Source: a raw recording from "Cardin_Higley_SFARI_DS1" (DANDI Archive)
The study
MeCP2 regulates gene expression; its loss causes Rett syndrome and its excess MECP2 duplication syndrome. The collection was made to compare large-scale neocortical activity in awake, head-fixed control, MeCP2 knock-down and MeCP2 overexpression mice.

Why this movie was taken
It is one recording of many, not chosen for what it shows. Female mouse 115, CRISPR MeCP2 knock-down; no stimulus is listed. Widefield view of the dorsal neocortex, both hemispheres from above; orientation may be rotated or mirrored. GCaMP brightens with pooled neural activity, each pixel pooling many cells; the authors corrected for blood-flow effects. Left: fluorescence, fixed contrast, gamma 0.7. Right: dF/F against each pixel's clip mean, -3.1% (black) to +2.7% (white), smoothed, with dim and noisy pixels damped. Midline and rear-vein changes are likely residual blood signal; mottling is noise. The clip is a 0-59.7 s excerpt, 200 frames, each averaging 3 raw frames (10 Hz); every 4th line was used and enlarged. No motion or bleaching correction was added; scale is not recorded. Wheel speed (2 s means) is mostly 10-35 cm/s, near zero at 22-24, 36-38 and 52-58 s, and 17 at 58-60 s. Face movement is highest at 36-38 s and lowest at 54-58 s.

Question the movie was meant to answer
How does cortical fluorescence vary over space and time in this animal, and does it relate to running or face movement?

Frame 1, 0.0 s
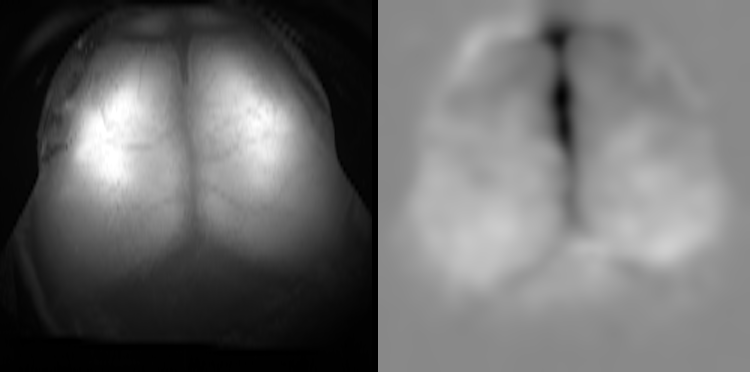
The dorsal neocortex of this awake mouse lies exposed to the camera as two hemispheres divided by the superior sagittal sinus. The sinus appears to fork toward transverse sinuses where the hemispheres diverge, so that end is probably posterior, with visual areas there and motor areas at the other end. Spiking and synaptic input raise calcium in GCaMP-expressing neurons, and each pixel pools many cell bodies and their surrounding neuropil. In other mice, locomotion and facial movement accompany arousal, when neuromodulators such as acetylcholine and noradrenaline alter cortical activity over wide areas. MeCP2 binds methylated DNA and shapes neuronal gene expression, so knock-down might change this coupling, but one animal without a control cannot show that.

The mouse is running as the clip opens, and the posterior and lateral cortex of both hemispheres sits modestly above its clip average, while parts of the frontal cortex are near or slightly below theirs. This roughly bilateral pattern fits a shared state-related drive, perhaps including visual areas, though one frame cannot tie it to running, and slow baseline drift or bleaching could contribute. The strongly negative midline most likely reports blood in the sinus rather than silenced neurons. The bright central patches in raw fluorescence probably reflect indicator expression and illumination more than momentary activity.

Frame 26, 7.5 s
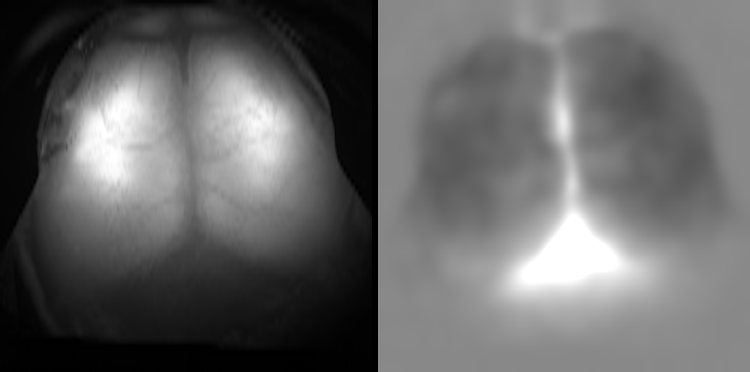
Over these seconds both hemispheres swing together above and below their clip averages while the mouse keeps running, so running alone does not set the level of cortical activity. Cortex rises by 0.6 s, and at 0.9 s paired mid-cortical regions are its highest parts. Posterior cortex is still raised at 1.2 s, most strongly at the posterolateral edge of one hemisphere, probably in or near visual cortex. The signal falls below average by 2.7 s and recovers by 3.9 s. From about 5 s, paired mid-cortical patches, at first stronger in one hemisphere, stand above a depressed frontal cortex, in a bin when running slows to 10 cm/s and face movement is high. Limb or facial movement could recruit them as probable somatosensory and motor areas. Cortex lifts again at 6.3 s, and by 7.5 s most of both hemispheres sits below average. Shared thalamic, callosal or neuromodulatory input could coordinate such reversals, which also make slow drift or bleaching an unlikely main cause.

The sinus and confluence saturate by 6.3 s; the confluence then drops below average at 6.6 s and saturates again by 7.5 s while cortex stays low. This mismatch favours residual blood-volume or oxygenation signal over neuronal firing, and makes adjacent medial cortex hard to interpret.

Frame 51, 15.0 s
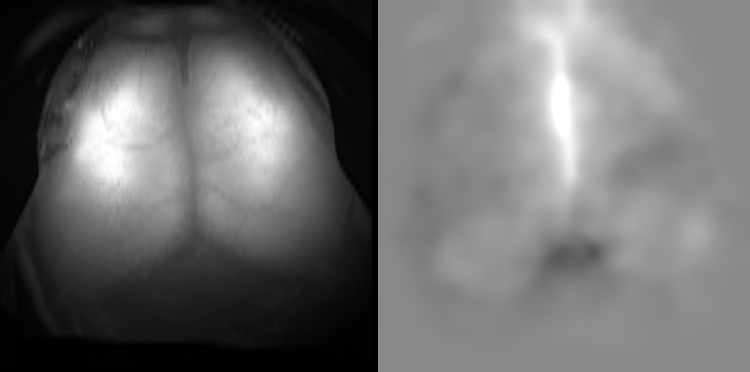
The cortex keeps shifting as a largely shared, two-hemisphere signal while the mouse runs without a listed stop, so these swings do not need running to start or stop. After lifting slightly from its low at 7.5 s, cortex dips again at 8.7 s, rises by 9.9 s, dips at 10.5 s and returns near average by 11.4 s. It is raised from 12.3 to 12.9 s, drops broadly from 13.5 to 14.1 s and recovers by 15.0 s. Fluctuating arousal or thalamocortical drive could do this.

Regional differences ride on top. At 8.7 s lateral mid-cortex of one hemisphere is near average while most other cortex is low. At 11.7 to 12.0 s paired mid-cortical patches stand above the rest, and at 15.0 s paired posterior patches, probably visual or neighbouring areas, are modestly raised.

The sinus weakens a purely neuronal reading: much of it darkens with cortex at 8.7 s and brightens with it at 9.9 and 12.6 s, so residual blood signal may contribute to the global swings. The confluence, however, opposes cortex at 13.8 and 15.0 s, so one vascular signal cannot explain everything.

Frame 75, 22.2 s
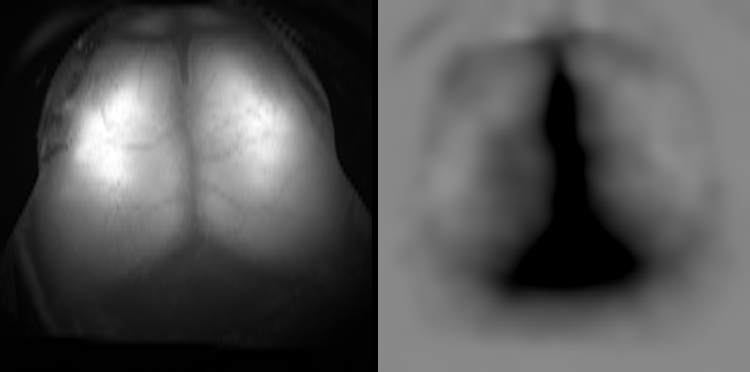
As the mouse slows and nearly stops around 22 s, the strongest change is along the venous midline. The confluence plunges first, at 21.3 s, before the listed pause, and the anterior sinus follows by 21.9 s; by 22.2 s both are strongly negative, with a shadow over adjacent medial and posterior cortex. Cortical silencing would not be expected to follow the sinus so closely. Lateral cortex of one hemisphere instead rises about 1% at 21.6 to 21.9 s and returns near average by 22.2 s, a one-sided event that the midline veins do not explain. Posture and trunk straining change as a mouse stops and could shift venous blood. The midline was also strongly negative during running at 0 s, so stopping is not required.

During the preceding run, both hemispheres dip together at 18.6 s, rise broadly at 19.8 s and return near average by 21.0 s, consistent with fluctuating shared drive. From 15.0 to 20.1 s, as the mouse runs at 31 to 33 cm/s, the anterior sinus stays bright while the confluence fluctuates. In other mice running raises cerebral oxygenation, including in frontal cortex [PMC6893036], so more oxygenated venous blood could brighten the anterior sinus.

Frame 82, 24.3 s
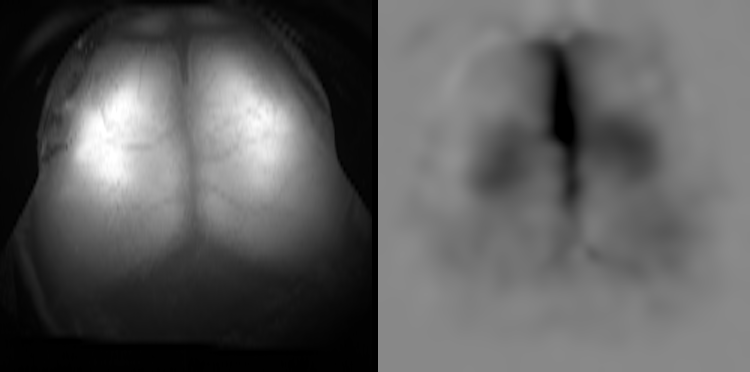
With the mouse nearly stationary, a matched pair of mid-cortical regions loses activity-related signal, more selectively than the earlier whole-hemisphere swings. Both are below average by 22.8 s, deepest around 23.7 to 24.0 s at about -2 to -2.6%, and partly recovered at 24.3 s, while frontal and far lateral cortex stays closer to average. Their position suggests limb somatosensory and neighbouring motor cortex, though without an area map this is a guess. Pausing would reduce limb feedback and motor drive there; in other mice, steady walking activates somatosensory cortex most [PMC10120783]. Running also raises blood volume in limb somatosensory cortex [PMC6893036]. More blood should dim fluorescence, so uncorrected volume would be expected to brighten these areas at a pause, not darken them, although oxygenation or imperfect correction could act differently.

The veins follow a different course. The confluence deficit shrinks sharply within 0.3 s, persists, then largely vanishes between 24.0 and 24.3 s, as the pause ends, while the anterior sinus stays strongly negative. The steps are abrupt, but the vessels do not visibly shift in raw fluorescence, so a sideways lurch of the brain is unlikely. The paired patches outlast the confluence deficit, so the two signals probably have partly separate causes.

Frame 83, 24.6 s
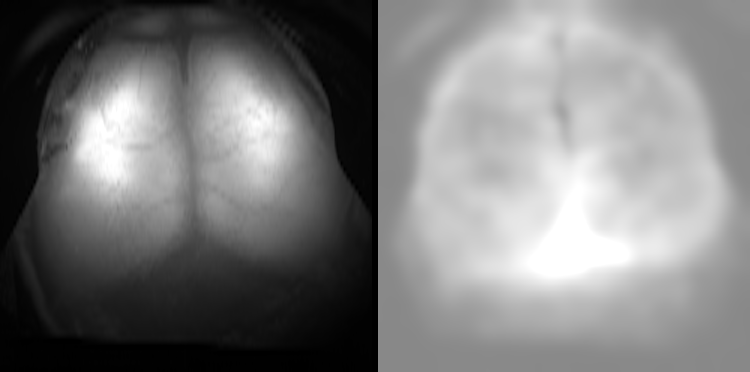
Both hemispheres jump from near or below average to clearly above it, by about 2%, within one 0.3 s frame, as the listed pause gives way to running. GCaMP can rise this fast when many neurons are recruited together, and in other mice spontaneous running begins with widespread cortical activation [PMC10120783]. That is a plausible part of this rise, but the 2 s wheel averages cannot show whether cortex or running changed first.

The paired mid-cortical regions are lifted too, yet remain slightly less raised than much of the surrounding cortex, as if the earlier local deficit is partly masked by a shared increase rather than fully reversed.

Much of the rise may not be neuronal. The confluence goes from below average to saturated, the anterior sinus loses its deficit, and the brightening reaches the outer rim and tissue behind the cortex. In other mice even calcium-insensitive GFP brightens by about 1% at running onset, largely because blood vessels block less light [PMC12119086]. Incompletely corrected blood signal as the mouse moves off therefore probably contributes, especially near the midline; the vessels show no matching sideways shift.

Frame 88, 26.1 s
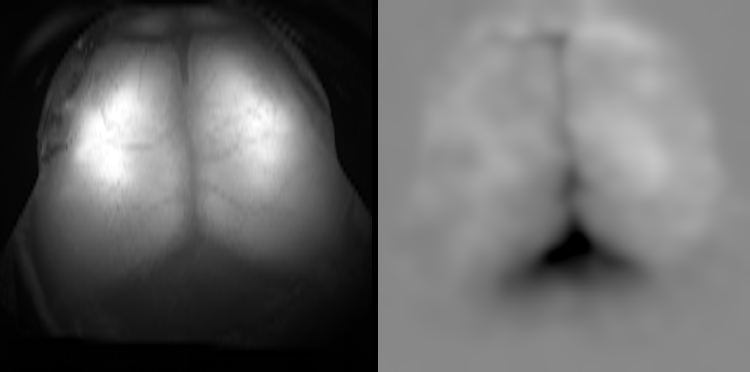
The cortex-wide surge at running onset is transient: both hemispheres peak at 24.9 s, then relax over about a second to slightly above average by 25.8 s, although the mouse is listed as running again. In this restart the cortical signal marks the transition more than running itself. A brief burst of arousal-linked drive, with calcium then clearing from neurons, would fit this decay; in other mice the widespread activation at running onset also diminishes once walking is steady [PMC10120783].

The paired mid-cortical regions, lowest of the cortex during the pause, become its most raised parts at 24.9 s, above 2%, as returning limb feedback and motor drive would predict. Mid-cortex then favours one hemisphere. A medial patch there stands out at 25.2 s, and at 26.1 s a broader area, overlapping one of the regions depressed during the pause, is its most raised part, while its counterpart stays near average. The asymmetry is unexplained.

The confluence falls from saturated at 24.9 s to near average by 25.5 s and strongly negative by 26.1 s without matching cortical loss, while the anterior sinus stays bright until 25.5 s. Shifting venous blood fits this better than neuronal firing and leaves the medial part of the surge doubtful.

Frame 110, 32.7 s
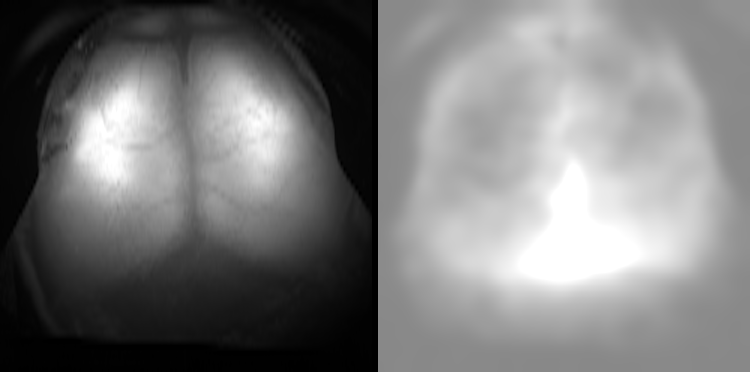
The cortex keeps rising and falling while the mouse runs without a listed stop. Frontal cortex dips near the midline at 27.3 s, then both hemispheres rise broadly from 27.9 s, frontal areas included, and stay raised at 29.4 s before returning near average by 30.6 to 31.5 s. Fluctuating arousal could drive this.

The paired mid-cortical regions then lose signal selectively, from 31.8 s, reaching about -1.4 and -1.9% at 32.1 s. The pattern resembles the first pause, yet the wheel averages 22 to 24 cm/s here. A brief stop or change of gait hidden within a 2 s average could lower limb feedback, or these areas may not need a stop to dim.

By 32.7 s the pair has jumped back to about +1%, and posterior and medial cortex is strongly raised. Visual and retrosplenial recruitment is possible, but the rise centres on a saturated confluence and also brightens the hemisphere rims and tissue behind. The confluence swings from strongly negative to saturated and back repeatedly, often opposing the anterior sinus. Shifting venous blood therefore probably explains much of this posterior surge; the lateral cortical part is safer to read as neuronal, but still uncertain.

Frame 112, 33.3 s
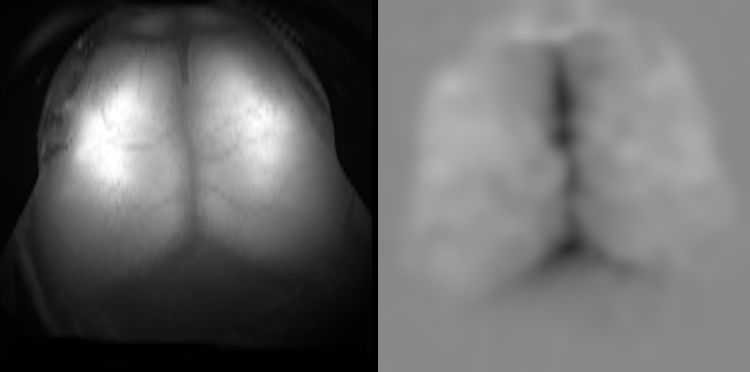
The posterior surge collapses within one 0.3 s frame while the mouse is still listed as running, which argues that much of it was not neuronal. The confluence goes from saturated at 32.7 s to clearly negative at 33.0 s, taking the glow over adjacent medial and posterior cortex with it. GCaMP usually needs a few tenths of a second or more to dim after firing stops, and falling activity would not be expected to leave a deficit tracing the veins. An abrupt shift in venous blood fits better; the vessels themselves stay in place in raw fluorescence, so the brain does not appear to slide sideways.

Both hemispheres are left with a modest, fairly even elevation. The paired frontal to mid-cortical regions that lagged at 32.7 s now nearly match their surroundings, and lateral cortex stays raised through 33.3 s. This steadier component could be shared, arousal-linked activity.

The anterior sinus darkens only by 33.3 s, after the confluence, shading the frontal cortex beside it. That lag suggests the veins do not change as one unit, so the medial frontal dip is unsafe to read as silencing.

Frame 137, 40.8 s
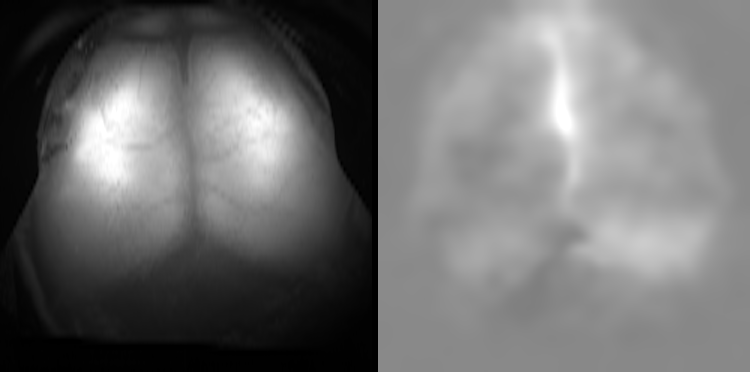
Most of both hemispheres activates strongly as the second pause begins, in the 2 s bin when listed face movement is highest. Both hemispheres first rise broadly at 34.5 s during running and fall back by 35.7 s. At 36.6 s they rise again together, by more than 1% in one frame and most in lateral cortex, while the sinus and confluence are near or above average. By 37.2 s the elevation has narrowed to mid- to lateral-frontal territories, probably including somatosensory and motor cortex, as the confluence plunges and shades posterior cortex. Whisking, other facial or limb movements, and the arousal accompanying them could recruit these areas without locomotion. This weakens my earlier suggestion that pausing itself removes their drive, since similar regions fell during the first pause. Because the cortex rose about 0.6 s before the veins darkened, venous darkening did not cause the rise.

The activation is brief. Cortex falls below average by 37.8 s and reaches its low at 38.1 s, deepest laterally, as running is about to be listed again. By 38.4 s one small mid-cortical patch stands out, and no broad surge follows, unlike the first restart. Cortex is near average at 39.6 s. Posterior areas, perhaps visual, rise unequally from 40.2 to 40.8 s, beginning while the sinus and confluence are saturated, so blood signal may contribute.

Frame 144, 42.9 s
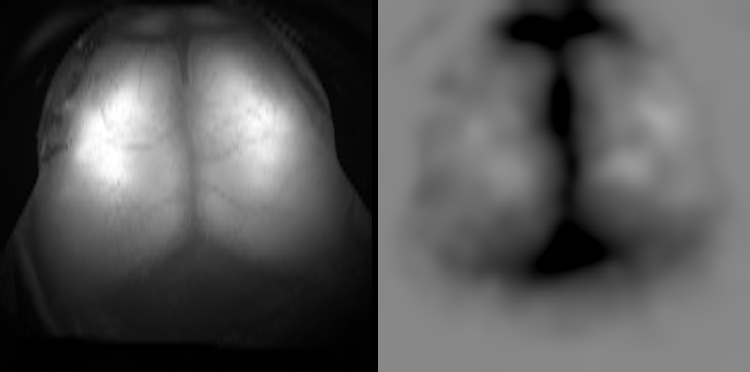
Paired mid-cortical regions become active while the mouse runs without a listed stop. The posterior rise fades by 41.1 s. After both hemispheres sag slightly below average by 42.0 s, most clearly laterally, a faint mid-cortical patch appears in one hemisphere at 42.3 s. Its weaker counterpart joins at 42.6 s, and both persist at 42.9 s, when a second, more lateral-frontal patch is raised on the stronger side. These are probably somatosensory and neighbouring motor areas, perhaps driven by limb or facial movement. The patches precede the full venous collapse and stay put through it, which favours neuronal activity, although the anterior sinus was already darkening.

Between 42.6 and 42.9 s the confluence and the veins at the frontal pole plunge to join the anterior sinus, shadowing medial and posterior cortex. A venous blood shift, perhaps from trunk straining, fits better than silencing, and no listed pause is needed.

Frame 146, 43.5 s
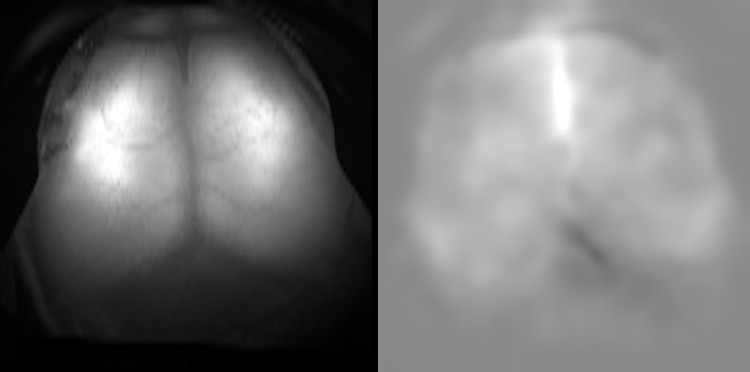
Both hemispheres move from focal mid-cortical activity to a broad, shared elevation within 0.6 s, with no listed stop in running. At 43.2 s the caudal patch on the formerly stronger side has largely merged into its surroundings, its lateral-frontal neighbour persists, and the opposite hemisphere gains a broader mid-cortical rise. By 43.5 s these foci are faint, and the posterolateral edges, perhaps visual or neighbouring cortex, are among the most raised areas. Brief sensorimotor recruitment giving way to arousal-linked drive could produce this sequence, though the patches proved shorter-lived than their earlier persistence suggested.

The veins recover from front to back: those at the frontal pole and the anterior sinus nearly normalise by 43.2 s while the confluence stays deeply negative. By 43.5 s the anterior sinus saturates and the confluence is almost average, leaving a thin dark line along one probable transverse sinus. A front-to-back order fits venous blood redistributing along the sinus better than firing, and residual blood signal probably contaminates medial frontal cortex and part of the global rise.

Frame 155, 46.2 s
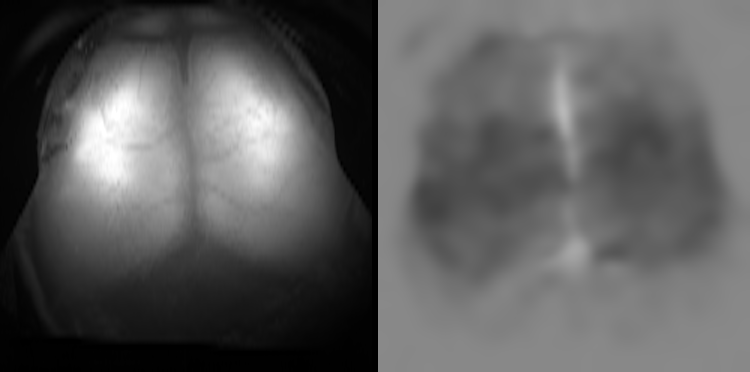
Both hemispheres lose their shared elevation and end in a broad dip, deepest across mid-cortex, while the mouse runs at about 30 cm/s. The elevation fades over about half a second, a pace compatible with calcium clearing after a brief shared drive. Cortex is below average by 44.4 s and near average at 45.0 to 45.3 s. Posterior and medial areas sag at 45.6 s before the deficit deepens and spreads laterally by 46.2 s, with frontal cortex less affected. Withdrawal of shared arousal or thalamocortical drive could do this, with a larger fall in probable somatosensory areas. Similar regions sank during the first pause, so stopping is not required.

The confluence is saturated from 44.4 to 45.0 s, joined by the anterior sinus at 45.0 s; the confluence nearly normalises at 45.3 s and flares again at 45.6 to 45.9 s. Cortex is lowest at 46.2 s, when these veins are only mildly bright, and lies anywhere from -0.6% to slightly above average while the confluence is saturated. A simple inverse vein signal therefore cannot explain the dip, though residual blood signal may contribute.

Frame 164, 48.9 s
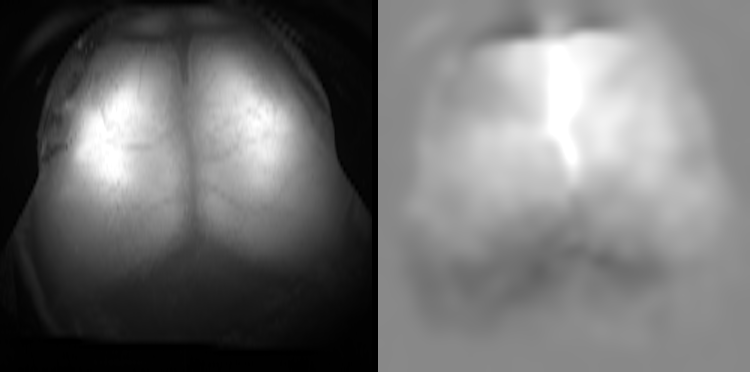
Mid- to lateral cortex of both hemispheres activates strongly with no listed stop in running. The earlier dip has largely reversed by 46.8 s, and cortex then stays near average until 48.0 s. Lateral mid-cortex of one hemisphere begins to rise at 48.3 s, while the confluence is still bright. By 48.6 s bilateral territories, probably somatosensory and motor, are well above average, more strongly in that hemisphere. This could be sensorimotor recruitment during a limb, facial or postural movement.

The sinus and confluence plunge between 48.3 and 48.6 s, after the one-sided rise has begun, as they also did after cortex rose at 36.6 s. One bracing movement could both engage these areas and shift venous blood, but venous darkening did not start the activation. Imperfect blood correction could still shape the pattern, especially next to the veins.

By 48.9 s the anterior sinus saturates and the confluence deficit nearly vanishes, repeating the rebound at 43.5 s. Mid-cortex keeps rising through this reversal, so it is the safer neuronal candidate. The bright medial frontal cortex beside the saturated sinus probably carries blood signal; only the hindmost cortex remains slightly low.

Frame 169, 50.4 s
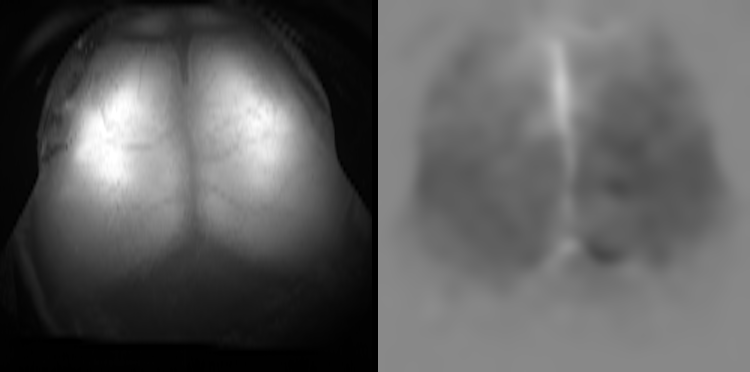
Activity in both hemispheres narrows to paired mid-cortical regions, then gives way to a shared dip, before the next listed pause. The broad elevation shrinks within 0.3 s, with far lateral cortex losing its rise at once, but the pair, probably limb somatosensory and neighbouring motor cortex, stays raised through 49.8 s. At 50.1 s it remains slightly above its surroundings as cortex falls below average, and by 50.4 s it is lost in a dip deepest across mid- to posterolateral cortex. The pair's gradual fading fits calcium clearing after sensorimotor recruitment, while the later dip could reflect withdrawn arousal or thalamocortical drive.

One side of the confluence plunges at 49.8 s and largely recovers by 50.1 s, while the anterior sinus stays bright but fades. Shifting venous blood fits this, and the pair's persistence through it favours a separate, probably neuronal source. The dip deepens after the confluence recovers, so that plunge does not explain it, though residual blood signal could contribute.

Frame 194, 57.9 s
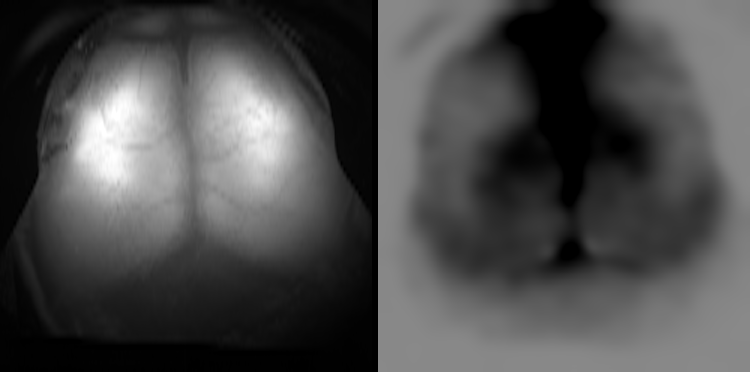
Paired mid-cortical regions lose activity-related signal throughout the long listed pause, repeating the first pause more deeply and for longer. After a further low at 50.7 s, cortex recovers toward average by 51.3 s. The pair is low by 52.8 s, reaches about -3% by 53.4 s, and stays near or below -2% through 57.9 s. With listed face movement lowest from 54 s, the probable limb somatosensory and motor areas may lack both limb feedback and motor drive. That refines my doubt at 40.8 s: stillness of body and face together may matter more than stopping alone.

A broader loss comes and goes on top. Posterior and frontal cortex sink with the pair at 53.4 to 53.7 s, recover partly by 55.5 to 55.8 s, when lateral frontal cortex stands near or slightly above average, and sink again from 56.7 s. Fluctuating arousal could do this, so it is not a uniform silencing. The anterior sinus stays strongly negative and its deficit widens over medial frontal cortex. The confluence goes from bright at 51.6 s to dark, nearly recovers by 55.8 s, then darkens again, in step with the broader loss. Slow blood change could therefore deepen that shared part, especially medially, but the pair's sustained deficit outlasts the confluence's recovery.

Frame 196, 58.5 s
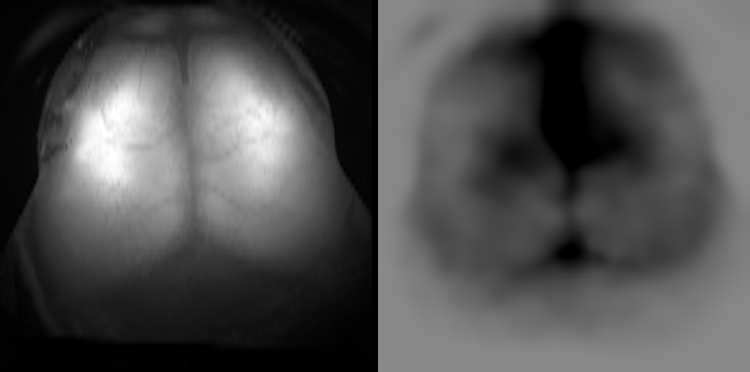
The paired mid-cortical regions barely change and remain the lowest parts of each hemisphere away from the veins, as the long pause gives way to a 2 s bin that averages running. The pair gains only about 0.2 to 0.3% between 57.9 and 58.5 s and posterior cortex lifts slightly, while frontal cortex stays at its low and nearly all cortex is below average. Returning limb feedback or motor drive could start a recovery, but this change is too small to show it, and the wheel average cannot show whether the mouse has moved off yet. No surge like that at 24.6 s has appeared.

The veins are still unsettled. By 58.2 s the wide shadow flanking the frontal sinus has narrowed, and the confluence is dark on one side and lighter on the other; by 58.5 s it is dark again. The vessels keep their position in raw fluorescence, so uneven venous filling is likelier than a sideways shift of the brain. The deficit nearer the sinus in one hemisphere now merges with it, making that side harder to judge.

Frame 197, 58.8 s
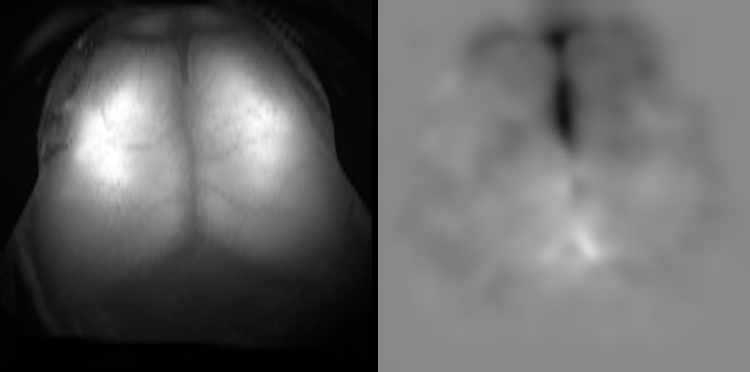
Both hemispheres jump by about 1.4%, from well below to near their average, within 0.3 s, within the bin in which running resumes. This resembles the first restart at 24.6 s, but so far cortex mainly regains its average, and frontal cortex stays slightly low. Arousal-linked recruitment as the mouse moves off could contribute, since GCaMP can rise this fast, but the wheel average cannot place running onset.

The paired mid-cortical regions recover most, by about 2%, losing most of a deficit that lasted about six seconds, yet remain faintly below their surroundings. Returning limb feedback could lift them. Slow blood-volume recovery alone could not act this quickly, which favours a neuronal part, though a fast shared optical change remains possible.

Part of the jump is probably vascular. The confluence flips from dark to bright along its forked edges, and the anterior sinus shadow shrinks to a narrow strip. The vessels do not shift sideways in raw fluorescence, so residual blood signal is the likelier contaminant, though movement in depth cannot be excluded. With the shadow gone, the deficit that had merged with it reappears as a separate faint patch, supporting a source distinct from the vein.

